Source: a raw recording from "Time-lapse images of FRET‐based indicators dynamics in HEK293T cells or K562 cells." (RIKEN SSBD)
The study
The authors test FRET-based indicators of binding between clustered protocadherins, cell-surface adhesion proteins, on neighbouring live human HEK293T cells. Two separately transfected populations were mixed and imaged 24 h later.

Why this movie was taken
It is one of a set of close-ups comparing original and optimized linkers, and matched and mismatched pairs. Here the pair is matched, with optimized linkers: both cells carry mouse γB2 with EC2-EC3 from γA3, lacking the intracellular domain. One has the donor mTurquoise2 in EC1, the other the acceptor Venus in EC5. Top, cyan: donor (405 nm excitation). Bottom, yellow: acceptor excited directly at 515 nm, not a FRET channel. Both panels show the same 27.6 x 7.2 µm field, one confocal plane, 60x. 60 frames, about 1.04 s apart, 0 to 61.3 s. Between frames 10 (9.3 s) and 11 (10.5 s), a full-power 515 nm pulse was aimed at an undrawn 2.8 µm circle, about 56% from the left and 52% from the top of each panel, to bleach Venus. Lightly smoothed, enlarged 3x (0.046 µm per pixel), fixed contrast per channel, no drift or fading correction; the brightest donor pixels saturate. Temperature unknown.

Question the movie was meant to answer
Does donor brightness in the targeted spot change after the pulse, compared with the rest of the contact, and how does the acceptor signal there behave over the following minute?

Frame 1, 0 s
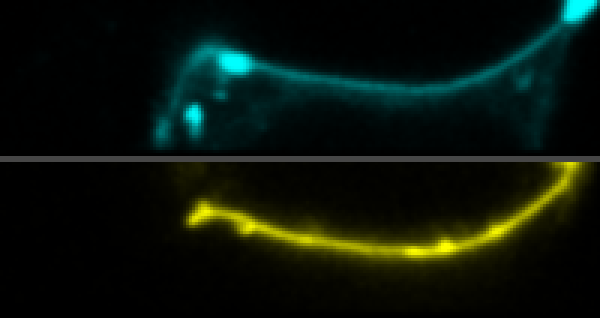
Two neighbouring HEK293T cells are held together by matched protocadherins, and the experiment asks whether the molecules facing each other across the contact are bound. In other structural work, clustered protocadherins bind as antiparallel pairs, with EC1 against EC4 and EC2 against EC3 (PMC5106212); the EC2-EC3 contacts carry much of the isoform specificity (PMC5001838). That geometry should bring mTurquoise2 in one cell's EC1 near Venus in the other's EC5, so bound donors pass energy to Venus and shine less. Bleaching Venus should then release donor brightness locally, while any Venus return would report how freely these molecules, lacking an intracellular domain, exchange along the junction.

Before the pulse, the contact looks established: donor and Venus trace the same curved junction, including the target near its middle. Venus is concentrated there, with small denser clusters, and is barely visible on free membrane, as expected if trans binding traps it. The donor cell lies below, since its fainter membrane turns down at both ends of the contact and donor-filled bodies, probably vesicles, sit inside it. Those away from the junction show no Venus; the large one at the contact's shoulder lies too close to junctional Venus to tell. The Venus cell is presumably above. The donor is modest along the junction, but this single frame cannot separate quenching from low donor density. Overlap at this resolution shows apposition, not binding.

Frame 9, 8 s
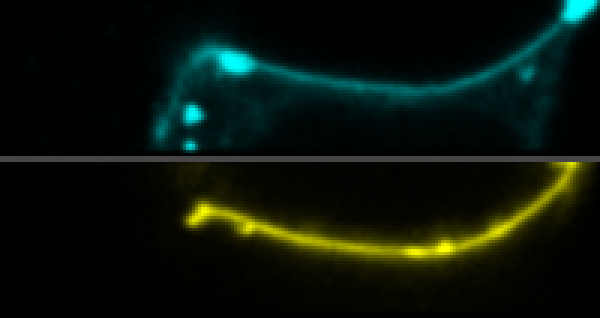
The junction holds steady while membrane traffic continues inside the donor cell, giving a stable baseline before the pulse. Donor and Venus keep the same curved path, and donor brightness at the target varies by only a few percent with no trend, so a local jump after the pulse would stand out. The main Venus clusters stay in place, as expected if trans-bound molecules are held in slow-moving assemblies, though eight seconds is too short to measure exchange. Venus fades by only a few percent along the whole contact, probably from imaging.

In the donor cell, the elongated donor-filled body becomes two by 3 s. The parts draw about 1.4 µm apart by 5 s and then nearly stop. The smaller one moves away from the contact at roughly 0.2 µm/s while the larger one shifts slightly the other way, so together they separate at about 0.3 µm/s. That run and pause suit motor-driven transport, probably of endosomes or secretory carriers, but fission and the parting of two touching vesicles look alike here. Fainter puncta near the contact shift and vanish within seconds, probably leaving the focal plane.

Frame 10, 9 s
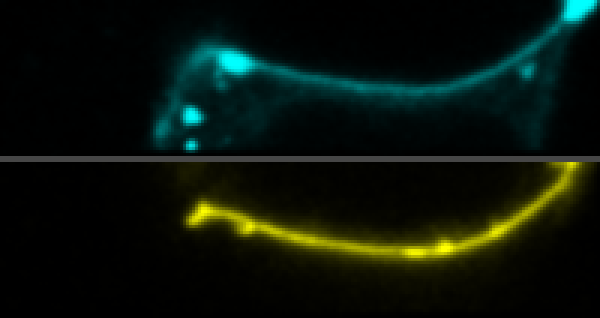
The junction is essentially unchanged in this last frame before the pulse, so the baseline holds. Donor and Venus keep the same path and similar strength at the target, and the two strongest Venus clusters stay put just beyond it. The pulse should therefore mainly strike the smoother, evenly filled stretch of junction, which suits a test of quenching.

Inside the donor cell, the two separated vesicles remain paused, so the earlier run has not resumed. A faint donor punctum becomes clearer just beneath the large body at the contact's shoulder. It could be a small carrier entering the focal plane or a bud from that body, and one frame cannot decide.

A small Venus density on the donor-cell side partly overlaps this large body, within about half a micrometre. The body may therefore carry some Venus, though a neighbouring junctional cluster would look the same.

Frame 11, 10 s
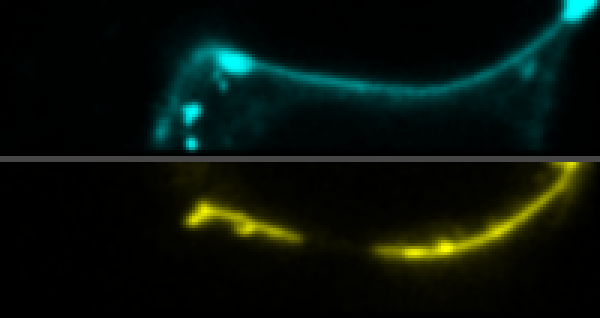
The pulse removes about 90% of Venus fluorescence from the target, and the donor there brightens by about a quarter, as expected if mTurquoise2 had been passing energy to Venus across matched protocadherin pairs. The Venus gap spans nearly 4 µm of junction at half depth, with a nearly empty core, and Venus just outside it dims slightly too, probably from the edge of the beam. The donor line stays continuous and is stronger over the gap than just before, while along the flanks it changes by no more than about 2%. The two membranes therefore remain apposed: the gap is lost fluorescence, not a torn contact. The rise corresponds to an apparent FRET efficiency near 20%, diluted by any unpaired donors. In other work, bleached yellow protein turning cyan, or cyan protein photoactivated by the bleaching light, can also raise donor signal (PMC3072413).

The Venus boundaries are sharp, and the strong clusters beyond the target persist, so little Venus has mixed across the edges since the pulse. This fits slow exchange of trans-bound molecules, but later frames must test it. Inside the donor cell, the upper of the paired vesicles changes outline, probably as part of ordinary traffic.

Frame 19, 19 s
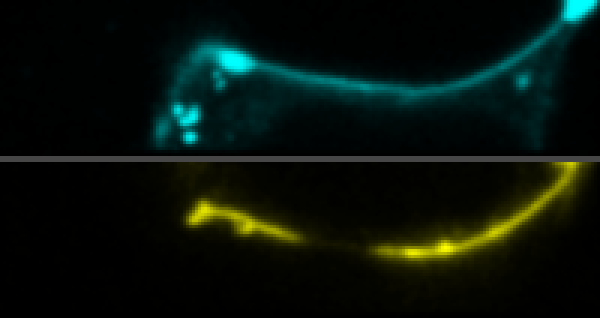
Most protocadherins in the target stay where they were bleached: nine seconds on, the Venus gap is still nearly 4 µm wide at half depth, and its margins have not softened measurably. A faint trace of Venus rises in the first few seconds to about 13% of its neighbours and then levels off. It appears across the gap without a gradient from the edges, so a small fast fraction, out-of-focus Venus or partial recovery of dimmed Venus would all fit. A freely diffusing membrane protein (about 0.1 µm²/s is typical in other cells) would have blunted the edges and roughly doubled the mean signal in the gap by now, so trans binding or crowding probably holds these molecules even without the intracellular domain. The neighbouring Venus clusters also keep their places. The donor line remains over 20% brighter through the target, as expected while donors face bleached partners, although a lasting photoproduct could look the same.

Traffic in the donor cell contrasts with this. The paired vesicles close up and touch at about 14–16 s, then separate without lasting fusion. The upper one broadens and by 19 s a small body extends toward the free membrane, perhaps a bud or a previously overlapping vesicle. Near the contact's other end, a diffuse donor density sharpens into a punctum by 16 s and drifts about 0.6 µm inward, possibly an endosome.

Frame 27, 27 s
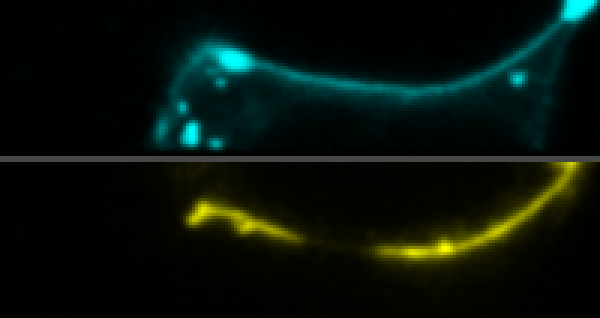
Protocadherin exchange along the junction remains very slow: about 17 s after the pulse, the Venus gap is still nearly 4 µm wide, with sharp margins and only the same faint trace inside it. Meanwhile Venus along the unbleached flanks has faded by roughly 10–20% from its pre-pulse level, probably through imaging, and the gap gains nothing visible. Most Venus molecules at the contact are therefore probably held in trans-bound assemblies. Donors in the target remain bright and continuous, about a fifth above their pre-pulse level, as expected if their partners are still bleached.

Inside the donor cell, the paired vesicles touch again at about 20 s and become one elongated body, which rounds up by 26–27 s. That rounding suits membrane fusion, but stacking in depth could look alike, and saturation prevents comparing their content. The small body near the free membrane has fully separated and holds its place, so it was a distinct vesicle by then, whether budded or previously overlapping. Another vesicle enters from deeper in the cell at 26 s. Near the contact's other end, the separate vesicle blurs, then sharpens again as it turns back toward the junction from about 24 s.

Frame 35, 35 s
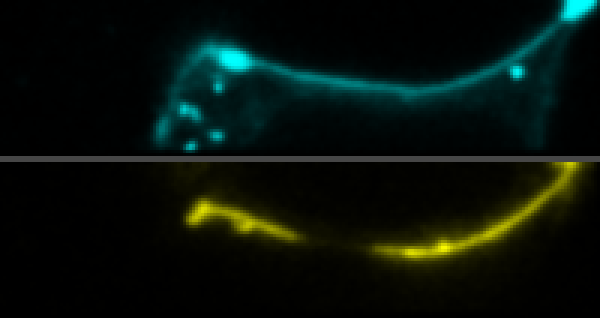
Protocadherins along the junction still barely exchange: 25 s after the pulse, the Venus gap remains nearly 4 µm wide, with no refill beyond the faint trace. The Venus clusters beside it keep their places, supporting a largely immobile, probably trans-bound pool. Donors in the target stay continuous, with no fall that would signal unbleached acceptors returning. At 29 s a donor punctum lights up on the donor-cell face of the junction beside a Venus cluster, nearly 2 µm beyond the gap, and fades by 33 s into a small donor bulge already there. A vesicle touching or joining the membrane, one forming from it, or a membrane fold crossing the focal plane would all fit.

The donor cell's vesicles keep joining and parting. The rounded body stretches from 28 s, bends toward the small vesicle by the free membrane and touches it by 30–31 s. This chain thins and breaks by 33 s, and by 34 s leaves a bent upper body and a round lower one, which dims as it nears the field's edge. So the earlier rounding was not a stable merger: brief fusion and fission, tubule formation, or mere clustering would all fit, as is common among endosomes. Near the contact's other end, the separate vesicle jitters and ends about 0.35 µm closer to the junction, its centre within about 0.55 µm, without visibly joining it.

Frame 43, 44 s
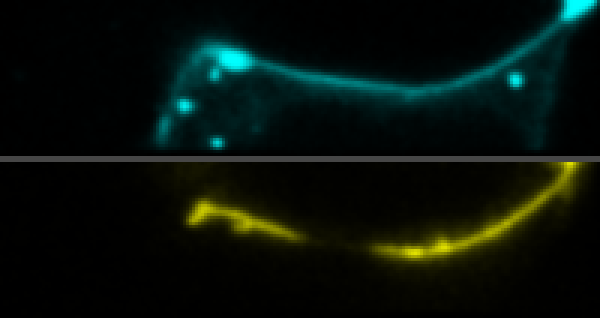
Protocadherins at the contact remain nearly locked in place 34 s after the pulse: the Venus gap is still nearly 4 µm wide, with only the faint earlier trace inside it. The donor stays bright and continuous through the target, so neither channel shows a visible return of unbleached Venus partners. Slow exchange continues to fit a mostly trans-bound pool, though crowding could also hold these molecules.

In the donor cell, the bent upper body keeps its two-lobed shape until about 40 s, then rounds up within a second or so, by 42 s. Tubule retraction, fusion, or rotation of two clustered vesicles would all fit, and its earlier rounding did not last. The lower round body left the field by 38 s. Beneath the large body at the contact's shoulder, the small vesicle moves about 0.5 µm closer and nearly touches it. Near the contact's other end, the separate vesicle comes within about 0.45 µm of the junction, too close to separate from it clearly, stays near until about 43 s, then retreats about 0.4 µm. It leaves intact and still bright, so no delivery to the membrane is seen.

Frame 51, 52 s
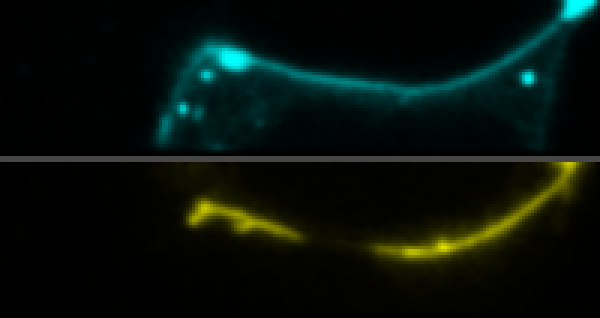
Protocadherins at the junction still barely move 42 s after the pulse: the Venus gap is nearly 4 µm wide, with sharp edges and only its faint early trace inside. Even diffusion at 0.01 µm²/s would have visibly blurred these edges by now, so most molecules are probably slower than that. Donors in the target remain bright, with no sign of renewed quenching. Venus along the rest of the contact, clusters included, is now about a fifth to a third below its pre-pulse level without shifting. The loss is shared by both flanks and does not feed the gap, so fading from repeated imaging explains it better than dispersal.

In the donor cell, the body that had rounded up earlier elongates again from about 47 s, and from 50 s a dimmer vesicle parts from it, lying about 0.7 µm away by 52 s. That fits fission, or two clustered vesicles parting. The small vesicle beneath the shoulder body moves off by about 0.4 µm, so their close approach led to no visible fusion. The vesicle that entered from deeper in the cell at 26 s fades out at about 49 s, probably leaving the focal plane. Near the contact's other end, the separate vesicle travels about 0.6 µm toward the free membrane, mostly between 47 and 51 s, without reaching it.

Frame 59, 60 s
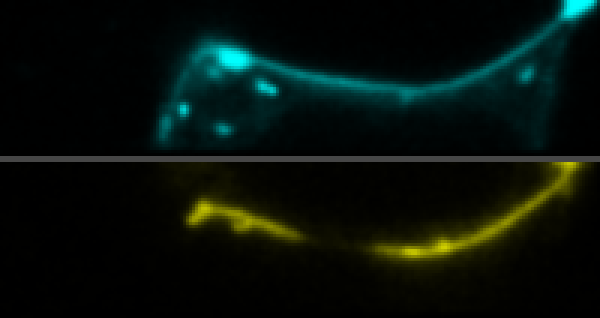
Protocadherins at the contact stay almost immobile 50 s after the pulse: the Venus gap is still nearly 4 µm wide, and its faint inner trace has not grown. The donor remains continuous and bright through the target, still more than a quarter above its pre-pulse level, so the movie has shown a local rise on losing Venus and no re-quenching. Together these fit matched pairs held in slow-exchanging assemblies. A photoproduct probably adds little: in two companion movies of mismatched pairs bleached the same way, the donor changed by only about 2%, within noise.

Donor-cell traffic continues independently. A vesicle appears from deeper in the cell by 53 s, close to where one faded a few seconds earlier, so it may be the same one back in focus. It moves about 0.6 µm toward the contact between 55 and 57 s, then pauses. Another appears just under the junction at 57 s and by 59 s is elongated and about 0.8 µm farther along, suggesting a motor-driven carrier or tubule, without visible Venus. The vesicle beneath the shoulder body approaches it and blurs, and the one near the other end dims abruptly by 58 s. Both remain faintly visible, so small movements in depth are likely, and no delivery to the junction is seen.

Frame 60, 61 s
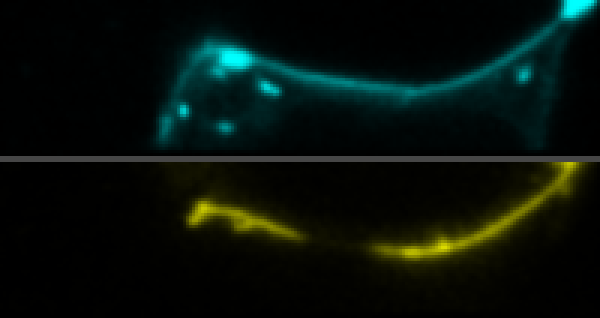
The protocadherins at the contact do not visibly change in this last second, so the movie ends 51 s after the pulse with Venus still missing from nearly 4 µm of junction and the donor still bright through the target. The local donor rise and lasting Venus gap fit energy transfer between matched partners in a largely immobile pool. Immobility alone does not prove binding, however, and this movie's stable donor brightness cannot by itself rule out a photoproduct.

In the donor cell, the small vesicle beneath the shoulder body brightens and lies about 0.3 µm closer to it, almost touching, but no fusion is seen. The vesicle near the contact's other end is also slightly sharper than before. Brightening this quickly suggests that both shift slightly in depth. The elongated carrier under the junction has nearly paused, still without reaching the membrane.

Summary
Matched protocadherins on two neighbouring HEK293T cells gather along a shared junction, where antiparallel trans pairing should bring mTurquoise2 in one cell close enough to Venus in the other for energy transfer. From 0 to 9.3 s the junction was stable: donor and Venus followed the same curve, Venus was barely visible on free membrane, and denser Venus clusters persisted. By 10.5 s the pulse had opened a Venus gap nearly 4 µm wide at half depth, with about 90% lost in its core, while the donor there stayed continuous and brightened by about a quarter, as expected if donors had been quenched. A faint Venus trace rose within a few seconds, but the gap's edges never softened and it did not refill through 61 s. Most molecules are therefore nearly immobile, probably through trans binding and crowding. Venus elsewhere along the contact faded by a quarter to a third by the end, probably from imaging. Meanwhile the donor cell kept trafficking donor-filled vesicles, which ran, paused, touched and parted. None was clearly seen to fuse with the junction, though one approached within about half a micrometre between 34 and 43 s, and a donor punctum at the junction from 29 to 32 s is ambiguous.

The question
The movie answers clearly on both channels, with a caution about cause. Between 9.3 and 10.5 s, mTurquoise2 rises by about 25% where Venus is lost and by no more than about 2% along the flanks. It stays 20–30% above its earlier level to 61 s. This supports energy transfer between matched cells, with an apparent efficiency near 20%, diluted by any unpaired donors. A photoproduct or donor photoactivation is possible in principle, but two companion mismatched pairs bleached the same way showed a donor change of only about 2%, within noise, while two other matched contacts rose by about 10% and 13%. That favours FRET, from few contacts. Venus falls to about 10% at 10.5 s, and the gap keeps its width to 61 s. Relative to the fading flanks, its core rises only from about 11% to 14%.

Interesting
1. Protocadherins without their intracellular domain barely exchange for 51 s, with apparent diffusion well below 0.01 µm²/s. Related γB4 without its intracellular domain forms ordered zigzag arrays between HEK293 cells (PMC11830823), and a similar array could hold these molecules. I am confident of the slow exchange, but less so of its cause. Bleaching Venus on free membrane, and at contacts carrying mutants that disrupt trans or cis binding, would separate binding from crowding.

2. Donor-filled vesicles away from the contact show no Venus, so partner molecules are probably not being pulled into the donor cell. Confidence is moderate: acid would dim Venus (pKa about 6) far more than mTurquoise2 (pKa about 3; PMC6032295), and one body near a Venus cluster is ambiguous. An acid-resistant acceptor tag, or neutralizing the endosomes, would test this.

3. The donor remains visible on free membrane while Venus is almost confined to the contact. Donor may therefore outnumber Venus, leaving unpaired donors that dilute the brightness rise. Confidence is low, because expression, focus and display scaling differ between channels. Calibrated counts of both tags, compared with the rise at many contacts, would test it.

